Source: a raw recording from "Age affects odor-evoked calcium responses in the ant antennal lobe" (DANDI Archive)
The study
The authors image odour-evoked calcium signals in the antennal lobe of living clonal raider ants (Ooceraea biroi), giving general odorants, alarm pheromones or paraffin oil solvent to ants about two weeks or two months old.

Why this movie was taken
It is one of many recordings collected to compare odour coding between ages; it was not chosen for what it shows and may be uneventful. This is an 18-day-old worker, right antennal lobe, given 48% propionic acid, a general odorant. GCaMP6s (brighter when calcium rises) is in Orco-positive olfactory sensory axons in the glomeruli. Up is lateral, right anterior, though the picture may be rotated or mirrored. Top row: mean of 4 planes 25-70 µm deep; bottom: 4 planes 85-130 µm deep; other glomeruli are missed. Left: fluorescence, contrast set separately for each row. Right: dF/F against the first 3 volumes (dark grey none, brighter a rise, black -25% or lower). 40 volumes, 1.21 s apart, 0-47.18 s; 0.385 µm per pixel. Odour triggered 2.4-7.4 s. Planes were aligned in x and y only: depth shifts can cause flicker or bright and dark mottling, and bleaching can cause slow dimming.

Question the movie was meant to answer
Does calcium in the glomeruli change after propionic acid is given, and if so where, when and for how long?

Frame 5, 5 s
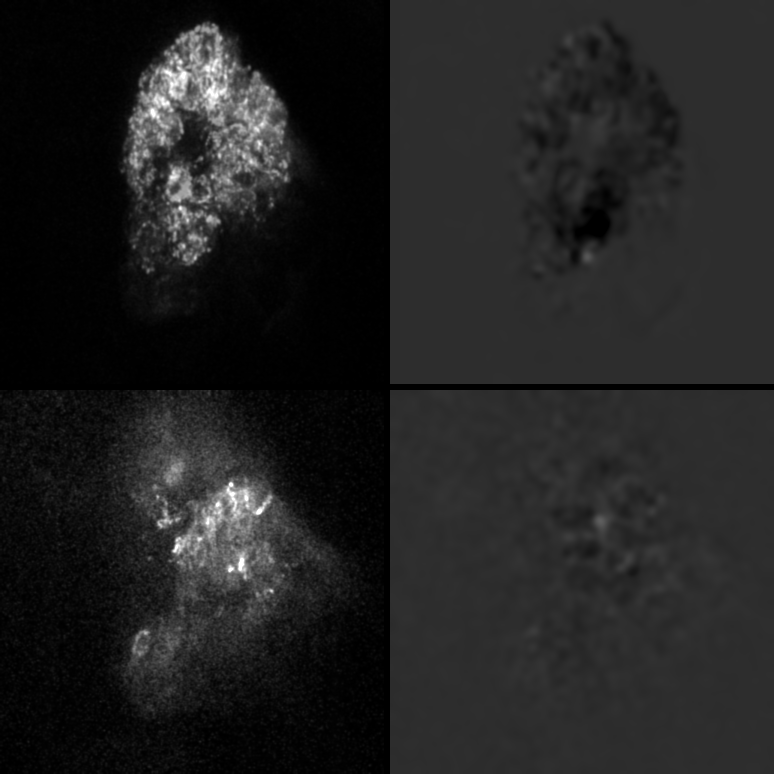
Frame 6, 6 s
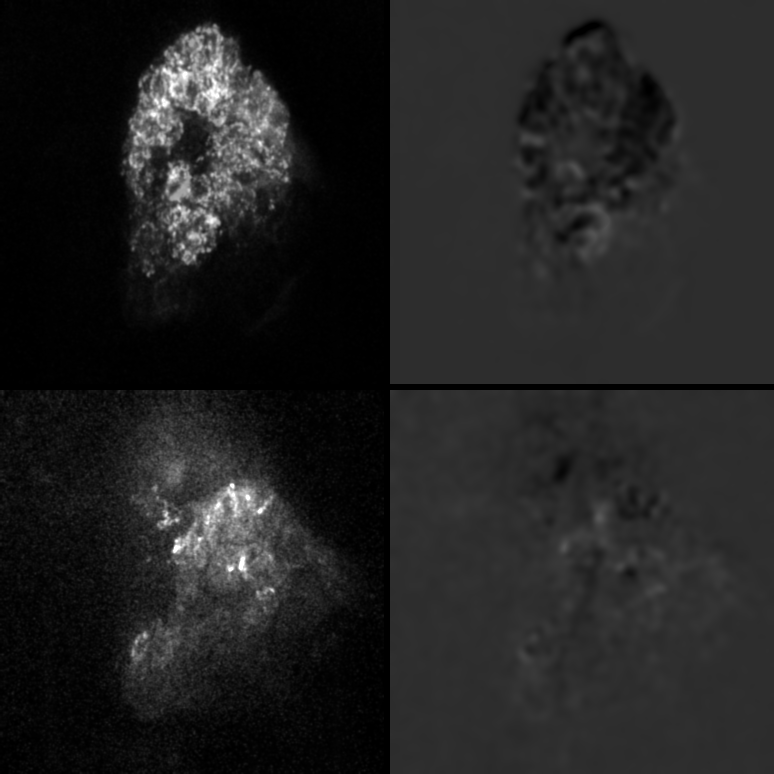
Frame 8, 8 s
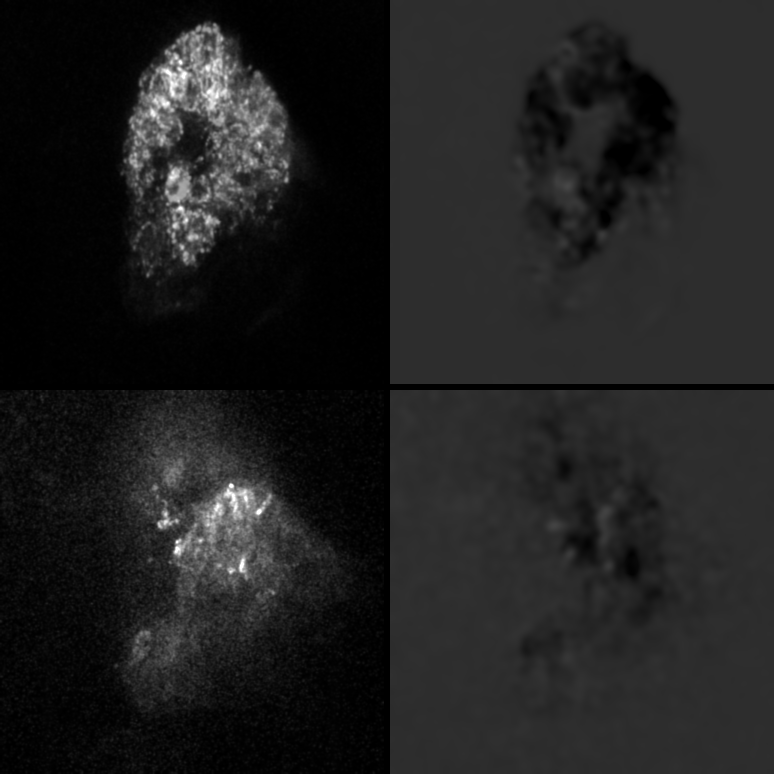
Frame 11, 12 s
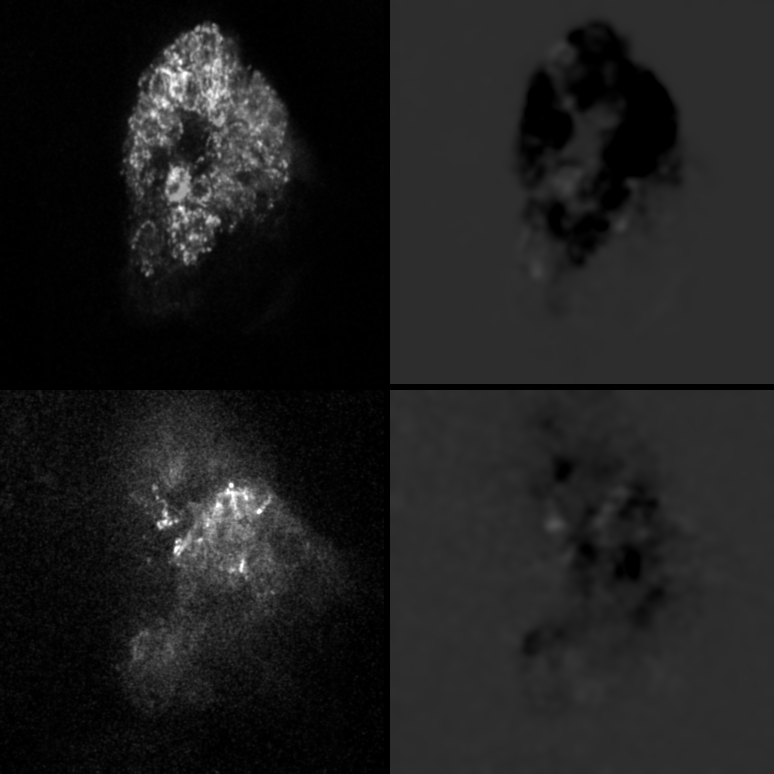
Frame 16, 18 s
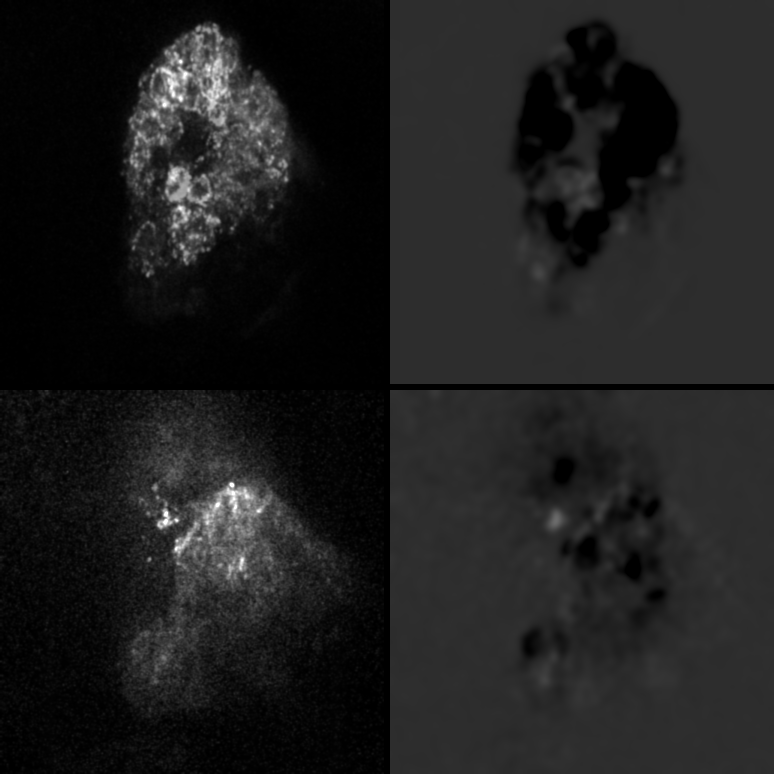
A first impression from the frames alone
General odorant followed by a broad, slow loss of GCaMP signal instead of excitation. Seen: the shallow mean falls from about 4 s to about -27% near 14-15 s and the deep planes reach about -20%, then partly recover. The notes report similar falls in three other propionic acid trials and a rise to isopropanol in this ant. Established: odorants can inhibit receptor neurons, and GABA can inhibit their terminals in Drosophila. Inference: suppression of tonic calcium, acid quenching of GCaMP, and odour-triggered tissue displacement all remain possible. A lobe-wide decrease is unusual against the sparse-excitation picture of odour coding.

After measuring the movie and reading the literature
Smell-nerve endings dim after acid odour in ants
In 4 of 4 propionic acid trials from three ants, the calcium-indicator glow of smell-nerve endings in the antennal lobe fell patchily by about 11-28% in the shallow planes, but one ethylpyrazine trial also fell by about 18%, and with no solvent or acidity control it is untested whether the cause is reduced nerve activity.

Three missing tests come first. No paraffin oil trial, pH reporter or calcium-insensitive marker was available, so the cause of the dimming is untested. One of two non-acid movies also dimmed: 3% ethylpyrazine, in a fourth ant, by about 18%. The fall is therefore not shown to be specific to acid.

What is seen is plain. Orco axons, which brighten when an odour excites them, lost fluorescence after propionic acid in 4 of 4 trials from 3 ants, with shallow minima of -27, -28, -25 and -13%. In this movie the shallow planes reached -27% at 14.5 s and recovered to -17%; most of the fall came after the trigger window. The deep planes reached -19% and hardly recovered; in the same-ant repeat they did not recover at all.

The dimming is patchy. Quarters of the shallow lobe kept 58, 68, 78 and 95% of their light, measured on volumes not used to define them. Ethylpyrazine was more even in the shallow planes (85-96%), but not in the deep ones (78-99%). In the one ant with two acid trials, the shallow maps agree at 0.48 early and 0.64 late, above every shifted control, and adjusting for brightness leaves 0.49 early. The deep maps agree early, barely above the controls, and not late. This is one pair in one ant. The isopropanol map differs, but its strong excitation makes it a weak control.

Depth movement is part of the picture. In the main shallow band the same puncta dim with their surroundings and the image does not drift towards other trials' baselines. In the same-ant repeat, however, the deep image does move towards them (0.44 to 0.62 and 0.69), outlines shift by 5-20% in several bands, and deep texture weakens more than brightness. Because each panel averages planes 15 um apart, small depth movement could create some patchiness. Three of the four acid trials also declined by 4-9 points before the odour.

I judge it about 0.4 likely that lower resting calcium in many axons is the main cause, with acid quenching, background loss and movement the alternatives.

The nearest known result is the source paper itself, which reports a 'very small negative deflection' to propionic acid in G2 and G3 of young ants. Its maximum projections and +0.2 threshold would miss most of a broad fall. Odour-driven decreases are known in Camponotus projection neurons and Drosophila receptor neurons. What remains new is the extent: a patchy loss over most of the imaged lobe in these 4 trials.

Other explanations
1) Acid quenching of GCaMP: about 0.2. For: slow, outlasts the odour, acid in 4 of 4. Against: dimming does not weaken away from the rim in the main movie (-23% edge, -33% deepest) and unequally dimmed zones adjoin; selective axonal acid loading stays possible. Needed test, a pH reporter: cannot be run. 2) Bleaching or background loss as main cause: about 0.2, and a likely contributor. For: ethylpyrazine -18%; over the first three volumes the shallow mean already drops 9 points in the same-ant repeat, 5 in the second ant, 4 in the third (0.7 in the main). Against: shallow recovery in 4 of 4; larger unevenness (shallow map SD 14-16% versus 5% for ethylpyrazine), though the deep ethylpyrazine map is patchy too (quartiles 0.78-0.99). Same-ant isopropanol ends at -3% shallow, but residual excitation could hide loss. 3) Depth movement as main cause: about 0.15. For: both bands could dim if tissue rose; shallow relative outline shrinks 5%, 8%, 5% in three of four acid trials and the third ant's deep outline grows by up to 20%; in the same-ant repeat the deep image moves TOWARDS other trials' baselines (0.44 to 0.62 and 0.44 to 0.69), a sign of depth movement; the main shallow image is briefly more like that trial's late image (0.46 to 0.56). Deep texture gain is below the brightness ratio in most zones (e.g. 0.53 versus 0.69). Against in the main shallow band: texture gain equals brightness ratio (0.50/0.58, 0.67/0.68, 0.80/0.78, 0.94/0.95; corr 0.83-0.90), and similarity to other baselines declines (0.45 to 0.35, 0.48 to 0.40). 4) After-effects of earlier odours in the random sequence: about 0.05, untestable.

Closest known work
Nearest: PMC11265976 (opened, source): same odour, axons and dataset; small negative deflection in G2 and G3. Left as new: the fall covers most of the imaged lobe, in 4 of 4 trials (3 ants), is patchy, reaches -28%, and in one ant the shallow map repeats. PMC2841603 (opened passages): Camponotus projection neurons, 12% of responses are calcium decreases, usually slower than excitation; second-order cells, ~1 s odours. PMC5676773 (opened passages): inhibitory odours lower constitutive receptor activity, basal firing and GCaMP in Drosophila glomeruli; single receptor types, other odours. PMC6957311 (opened passages): acetic acid raises chloride at the Drosophila antenna tip without significant Ca2+ response; the authors note that acetic-acid-activated coeloconic neurons are outside their Orco-Gal4 line. Different reporter, place and species. PMC4994068 and PMC4282566: search results only, not opened. PMC10334690 (same group, 2023) not readable.

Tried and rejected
Mask selection: whole-frame sums show the fall too. Baseline choice: volumes 1-5 shrink shallow minima by 1.5-3 points only. Patchiness from noise or from selecting zones: rejected by odd/even volumes in the acid movies, r=0.91-0.99. Lateral drift and saturation: small. Map similarity from shared brightness: shallow partial r is unchanged at 0.49. Fall versus baseline brightness: weak (-0.19, 0.00), uninformative. Claims withdrawn from my first draft: that depth drift is unsupported in general (it is present in the same-ant repeat's deep band) and that texture gain tracks brightness everywhere (clean only in shallow bands of the main ant and roughly in the third ant; in the second ant 0.48-0.85 against 0.60-0.97). Display processing: planes are averaged in fours, aligned only in x and y and smoothed by 0.8 px. This cannot create a whole-band fall without a change of light or depth, but mixing planes 15 um apart could turn a small depth movement into patchy dimming. The dark dF/F panels clip at -25% and overstate uniformity; I used the fluorescence panels. Mosquito searches were refused at the limit.

